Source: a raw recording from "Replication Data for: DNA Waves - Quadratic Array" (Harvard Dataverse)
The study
Cell-free polymer physics, with no cells or enzymes. Solutions of purified, fluorescently stained DNA are pushed by pressure through a microfluidic channel holding a square array of fixed micropillars (about 18 µm pitch). DNA length, concentration, buffer and pressure vary between recordings.

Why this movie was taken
It is one of that series, not chosen for what it shows, and may be uneventful. It holds 10 kbp DNA at 422 ng/µL in 5x TE with beta-mercaptoethanol (inferred 3%). Pressure was changed from 0 to 900 to 2900 mbar; when is unknown. Widefield, 10x, mid-array (inferred). Grey is DNA-bound dye (YOYO-1 per the paper); brightness roughly follows local DNA amount and illumination. Pillars and walls are dark. Single molecules are not resolved. 357 frames, 84.2 ms apart, 0 to 29.97 s; about 2.13 µm per pixel (inferred). Raw frames are averaged in time bins, blurring fast motion, and fluid can pass several pillars between frames. Flow direction is not recorded. Fewer raw frames were stored from 19 s, so noise can rise. One wholly black frame is a dropped frame. Contrast is fixed within this movie and not comparable with others.

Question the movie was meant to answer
How, if at all, does the distribution of DNA across the array change over time as the driving pressure is changed?

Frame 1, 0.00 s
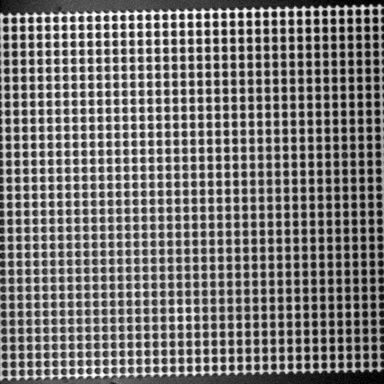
The system is a crowded solution of DNA coils moving, when driven, through a lattice of fixed posts. A 10 kbp molecule is about 3.4 µm long when straight but rests as a random coil a few tenths of a micrometre in radius, far smaller than the gaps between pillars. At 422 ng/µL, I estimate a few times the overlap concentration, so neighbouring coils interpenetrate. The salt in 5x TE screens much of the repulsion between the charged backbones.

Under pressure, flow shears and stretches the coils around each pillar, while thermal motion pulls them back into coils. If stretching outpaces relaxation, elastic stress builds up. In other polymer solutions this can destabilise flow even with negligible inertia, and can couple to local concentration. Raising the pressure tests whether that happens here and whether it redistributes the DNA.

For now the DNA is spread evenly: stain fills the gaps in row after row between the side walls, with no bands, depleted zones or accumulations around particular pillars. The gentle decline in brightness across the array is probably uneven illumination rather than a DNA gradient. Uniform DNA would look the same at rest or in steady, weak flow, so this frame cannot show whether pressure is already on.

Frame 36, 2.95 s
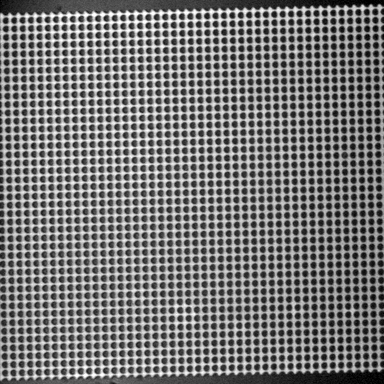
The DNA solution stays evenly mixed and shows no sign of movement for 2.8 s, then responds abruptly. Until 2.78 s the stain in the open lanes and in the gaps behind the pillars holds constant to a fraction of a percent, and no aggregate drifts past. With no pressure, thermal motion would carry a 10 kbp coil only a few micrometres in this time (my estimate, less when coils overlap), so an even solution at rest would look like this. A smooth flow carrying no aggregates would too.

By 2.95 s the signal has fallen by roughly 2 to 3% over the whole field at once. Bleaching would be gradual and a passing front would enter from one end, so a change this sudden and uniform is probably mechanical: the first pressure step setting the solution in motion. Part of the drop may come from the channel deforming or shifting in focus; DNA stretching and moving within each gap is the other candidate. No lane is yet richer than its neighbours. A slightly brighter patch among a few pillars stays put.

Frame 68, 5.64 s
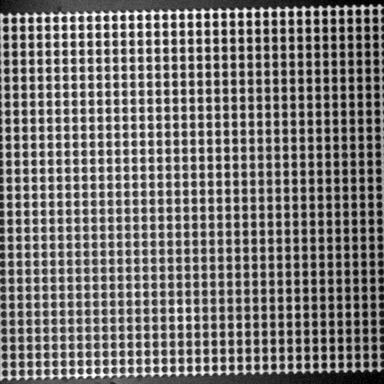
The DNA signal now stays rearranged at the scale of single pillars, as expected if the solution is being driven. The open lanes along the channel grow dimmer relative to the shoulders of the pillars, by close to 9% at 3.8 s, and remain about 8% down at 5.64 s, while the overall signal dips and then slowly returns toward its starting level. The change is shared by pillars throughout the field, so it is not a passing clump.

One reading is that fast flow thins and stretches DNA in the lanes while slower fluid hugging the pillars keeps more of it. Pressure could also bulge the channel and blur the pillar edges, which would dim lanes and brighten shoulders without moving any DNA; the frames cannot separate these fully.

Sorting over larger distances has not appeared. Neighbouring lanes stay equal to within a few tenths of a percent, and only the lanes nearest the two walls, chiefly on one side, are one or two percent dimmer than the centre. No aggregate passes to give a speed. The brighter patch has not moved and is probably stuck to the array or part of it.

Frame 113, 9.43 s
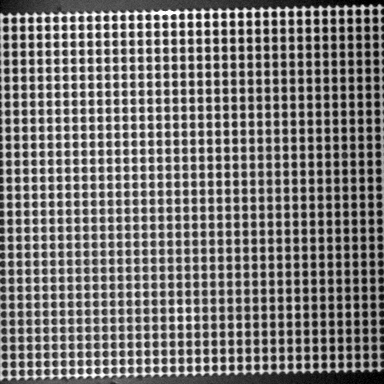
The DNA solution undoes most of its earlier response and then flows slowly along the channel. Between 5.64 and about 6.2 s the open lanes regain much of the signal they had lost, and the field ends 2 to 3% brighter than at the start. The recovery is simultaneous along the channel, so it is probably a drop in driving, with coils recoiling and the channel relaxing, rather than a front of fresh DNA.

From about 7.4 s faint stain-rich specks cross the array at about 1.2 mm/s, and from 8.3 s a bright aggregate follows beside one side wall at about 0.4 mm/s, all moving toward the more brightly lit end. The slower pace beside the wall fits drag there, so the lone aggregate understates the flow further in. In a companion recording of the same solution at 200 mbar a speck moves at about 2 mm/s, so this is more like a weak residual flow than 900 mbar.

The bulk DNA stays well mixed, with no separate rich and poor lanes. The stationary bright patch stays put despite the flow, supporting attachment to the array.

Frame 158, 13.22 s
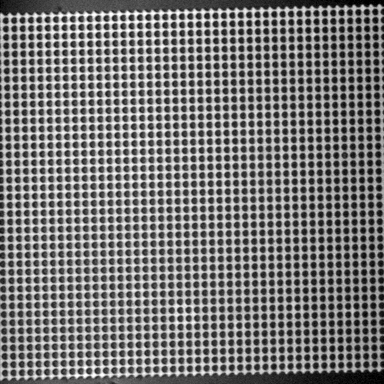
The DNA solution keeps flowing slowly toward the more brightly lit end, and the lanes beside the walls gradually lose DNA signal. The wall aggregate continues at about 0.4 mm/s and leaves by about 10.5 s. A smaller aggregate crosses well inside the array between 10.0 and 10.9 s, and a fainter one between 11.7 and 12.6 s, both at about 0.95 mm/s, so flow in the body of the array is more than twice as fast as beside the wall and nearly steady.

From about 10 s the outermost lanes dim slowly, by roughly 5% on the aggregate's side and 4% on the other, while the centre loses about 1%. The dimming near the aggregate's wall is deeper upstream, as expected if slightly DNA-poorer fluid is drifting in along the edges. Neighbouring lanes elsewhere stay alike, and no waves form.

At 0.95 mm/s a coil passes a pillar about every 19 ms. Scaling down the 1.43 s measured for 48.5 kbp DNA (PMC10893274), I estimate that 10 kbp DNA relaxes in roughly 10 to 80 ms, so some stretch could survive from one pillar to the next.

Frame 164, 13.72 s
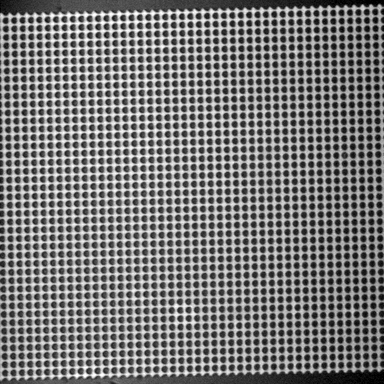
The DNA solution did not visibly change over this half second. Stain fills the gaps evenly across the middle of the array, neighbouring lanes stay alike, and the lanes nearest the two walls remain a few percent dimmer than the centre. The patch among a few pillars is still fixed in place.

If flow continues near the 0.95 mm/s of the last aggregates, the solution in each gap has been replaced more than twenty times, so this evenness comes from renewal by similar coils rather than from a still solution. The slightly DNA-poor edges would then be supplied from upstream, not made afresh in view.

No new aggregate passes to confirm the speed. A step to 2900 mbar should raise it many-fold, because this flow is slower than expected even for a few hundred millibar. Transit between pillars would then fall far below my estimated relaxation time and stretch would accumulate. Nothing here shows that such a step has begun.

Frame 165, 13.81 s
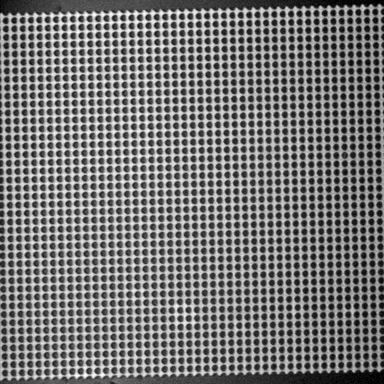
The DNA solution responds abruptly within this single 84 ms step. The open lanes dim by about 6% relative to the pillar shoulders, the whole field loses roughly 2% of its signal, and the lanes beside both walls lose about 3%. The change appears in all parts of the array together, so it is probably a rise in pressure felt everywhere at once rather than a DNA-poor front flowing in. It resembles the drop at 2.95 s but is deeper in its first frame.

At this stage single coils could already be stretched: even at the earlier 0.95 mm/s they would pass four or five pillars in one step, and under stronger drive many more. Sorting between lanes would take longer, because it needs stress to build over many pillars and DNA to shift sideways; neighbouring lanes are still alike.

Some of the dimming may be optical, from the channel bulging under pressure and blurring the pillars, and one frame cannot separate that from DNA leaving the lanes. The fixed bright patch persists.

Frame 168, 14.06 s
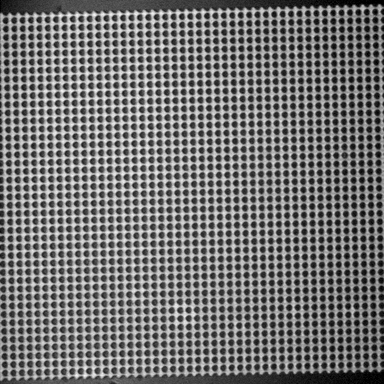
The DNA is now being redistributed, most strongly at the walls and behind the pillars. By 14.06 s the five lanes beside each wall have lost about 11 to 14% of their starting signal, against about 5% in mid-array, and the open lanes are dimmer relative to the pillar shoulders than at any earlier time. Many pillars carry a small dark point on the side facing the more brightly lit end, which earlier aggregates identified as downstream.

These points fit thin DNA-poor wakes. In other DNA solutions, stable zones depleted of DNA form between pillars as flow speeds up (PMC10603618). Fast flow would stretch coils past each pillar and let few enter the sheltered fluid behind it. The timing, within 0.3 s of the abrupt change at 13.81 s, suggests a large pressure step, probably to 2900 mbar, although no pressure is recorded in view.

A focus shift or bulging channel could sharpen or blur outlines and contribute to the overall dimming. It explains the extra loss beside the walls less well, and that loss makes this a response of many lanes, not only of single pillars.

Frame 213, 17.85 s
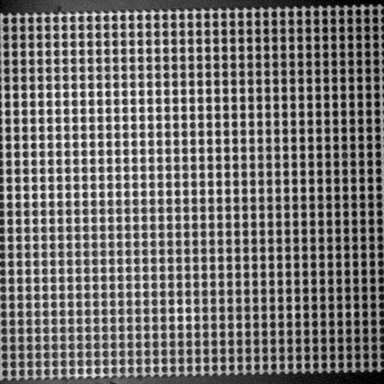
The DNA sorts into richer and poorer lanes running along the channel, beside two DNA-poor margins. From about 14.2 s stripes one or two lanes wide appear and run the length of the view; by 15 s mid-array has recovered most of its signal, but the five lanes beside one wall stay about 16% below their starting level and those beside the other about 10%. At 16.8 s two adjacent lanes near the centre gain 4 to 6% within about 0.4 s while the next lane loses about 1%, and the new pattern holds to 17.85 s. A focus shift would not change neighbouring lanes in opposite directions, so this is probably real redistribution. The dark points behind pillars fade by about 15 to 16 s, so those wakes were transient.

A stain-rich aggregate crosses as a long streak at 16.17 and 16.25 s, moving at least 5 mm/s and probably nearer 20. At that speed a coil would pass a pillar in about 1 ms, far less than its estimated relaxation time, so stretch should carry from pillar to pillar and could sustain the lanes. No regular travelling wave is seen, though averaging would blur one.

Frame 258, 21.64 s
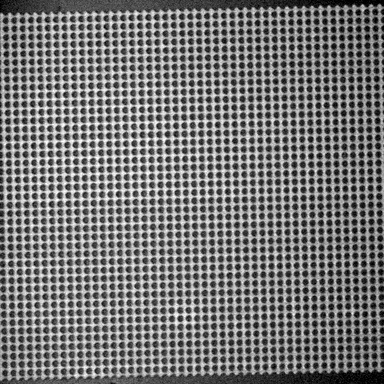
The DNA keeps its lane pattern between 17.85 and 21.64 s, so the sorted state is sustained rather than a passing disturbance. The same lanes remain rich or poor along the whole view, and the DNA-poor margins stay about 16% and 10% below their starting level. A group of lanes about a quarter of the way across from the more depleted wall loses a further 2%, so the pattern is stable but not frozen. The grain over gaps and pillars comes with fewer raw frames being stored and is noise, not clumping.

At the speed shown by the last aggregate the whole field is replaced many times each second, so fresh DNA must be steered into the same lanes again and again. Probably each stretched stream sheds DNA and stress into the same track from pillar to pillar. With fewer raw frames averaged, a fast wave would be smeared less than before, yet no wave rises above the noise. In related work, DNA shorter than the spacing between pillar rows formed no travelling waves (PMC10893274); these molecules, at 3.4 µm, are well below 18 µm.

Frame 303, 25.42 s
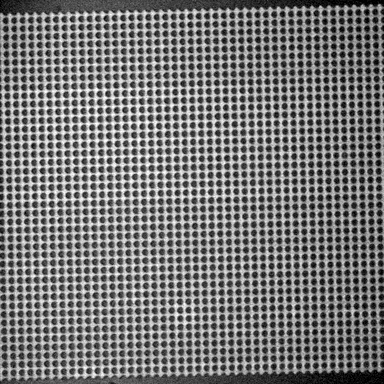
The DNA stays sorted into lanes while one group of them refills. The lanes about a quarter of the way across, which had been losing signal, gain 2 to 3% between about 23 and 25.4 s, the rest of the stripes hold, and the lanes beside the walls stay depleted. The channel therefore holds a persistent but slowly rearranging pattern, as might be expected if streams of stretched DNA occasionally settle into a different path between the pillars.

The solution is still moving fast. A stain-rich aggregate appears at 23.66 s as a streak at least 370 µm long and is absent in the frames before and after, so it covers some twenty pillars during one stored exposure, much faster than the flow before 13.8 s.

The array is not visibly collecting DNA. The fixed bright patch neither grows nor sheds material, and no new deposits build up, so the coils are probably slipping round the posts rather than hooking on them, as expected for molecules far shorter than one pillar spacing.

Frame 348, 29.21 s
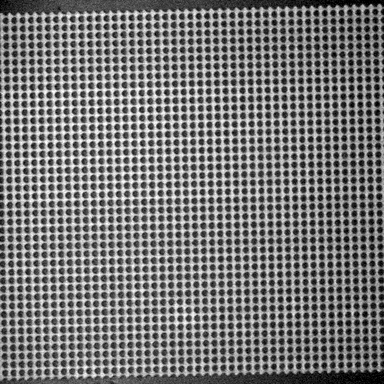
The DNA distribution has settled, with its lanes and margins kept almost unchanged from 25.42 to 29.21 s. The same stripes run the length of the view, the lanes beside the walls remain about 15% and 9% below their starting level, and the centre has returned to roughly its starting signal. A few lanes bordering the more depleted margin gain 2 to 3%, so that margin narrows slightly. The fixed bright patch persists.

A pattern that lasts this long under flow fast enough to renew the field many times per second must be set by the flow itself. The likely cause is elastic stress: coils that cross a pillar spacing faster than they can relax would stay stretched, and streams carrying more or less DNA could then hold their tracks. The DNA-poor margins show that the lateral distribution has changed relative to the start, although signal reports local DNA only roughly, and stretching or channel deformation may add to the loss.

No aggregate passes in this interval to give a new speed, and any fluctuation faster than a frame would be missed.

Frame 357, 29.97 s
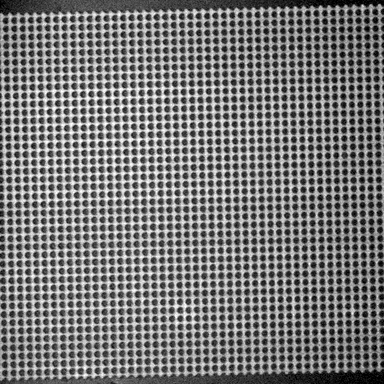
The DNA is being redistributed again as the movie ends. From about 29.8 s a band of some five lanes, about four fifths of the way across from the more depleted wall, first dims by about 2%; by 29.97 s a broader band of about ten lanes is 2 to 3% brighter than before. It runs through the length of the view, is coherent over neighbouring lanes and is about three times the usual variation between frames, so it is not the grain that affects single specks.

This is probably a parcel of DNA-rich fluid, or a short-lived shift of streams between lanes, sweeping through at high speed. The balance between open lanes and pillar shoulders, which shifted at each earlier abrupt change, stays the same, so a new pressure step is less likely. The recording stops before the band passes or settles, so it cannot be called a wave or a lasting state.

The longer-lived stripes, the DNA-poor margins and the fixed bright patch are still present. Longer DNA, which relaxes more slowly, would be a fair test of whether such disturbances grow into regular waves.

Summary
The system is a solution of overlapping 10 kbp DNA coils that pressure drives between fixed pillars. Flow stretches the coils, thermal motion recoils them, and DNA can sort into rich and poor zones when stress is carried from pillar to pillar faster than it relaxes.

The DNA was even and showed no movement until 2.86 s. At 2.95 s the whole field dimmed abruptly, and by 3.8 s the open lanes had dimmed by about 9% relative to the pillar shoulders. From 5.7 s most of this reversed. Aggregates then moved toward the more brightly lit end at about 1 mm/s in the array and 0.4 mm/s beside a wall, and from about 10 s the edge lanes slowly dimmed.

At 13.81 s a second, larger response began. Within 0.3 s the lanes beside the walls lost 11 to 14% of their signal and brief dark wakes appeared behind pillars; from about 14.2 s rich and poor lanes formed along the channel. Lanes and depleted margins lasted to the end, with small rearrangements at 16.8 and 23 to 25 s. An aggregate at 16.2 s moved at least 5 mm/s, probably nearer 20. From 29.8 s a broad band of lanes changed again. From about 19 s the added grain was recording noise.

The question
The distribution did change with driving, though modestly. The timing suggests 900 mbar from about 2.9 to 5.7 s, weak drive or residual flow until 13.8 s, and 2900 mbar afterwards. This is inference, since pressure was not recorded; the slow flow at 7 to 13 s is below the 2 mm/s of a companion recording at 200 mbar. The first step dimmed lanes around every pillar without separating one lane from another. The second produced lasting lanes, differing by a few percent, and margins about 16% and 10% below the start. In a companion recording stepped from 0 to 2000 mbar, similar lanes appear on the step and fade after release, which supports a link to pressure.

No regular travelling waves were seen, in line with work finding none for DNA shorter than the row spacing (PMC10893274). Fast waves blurred by averaging could have been missed. Part of the overall dimming may come from focus or a bulging channel, and signal is only a rough measure of DNA.

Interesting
First, rich and poor lanes persisted for some 15 s although the field was renewed many times a second. Elastic stress holding streams in their tracks is a likely cause. I am confident that the lanes exist and less sure why. A second dye marking the solvent and a series of DNA lengths would test this.

Second, both margins became DNA-poor, faintly before the second step and strongly after it. Coils may migrate away from the walls, or poorer fluid may arrive from upstream. Imaging the inlet and mid-array together would distinguish them.

Third, two adjacent lanes near the centre gained 4 to 6% in about 0.4 s at 16.8 s, and a band of about ten lanes changed at the very end. They may be switches between flow paths. Confidence is moderate for the first and low for the second, which is cut off. Unaveraged frames with logged pressure would show whether they recur.

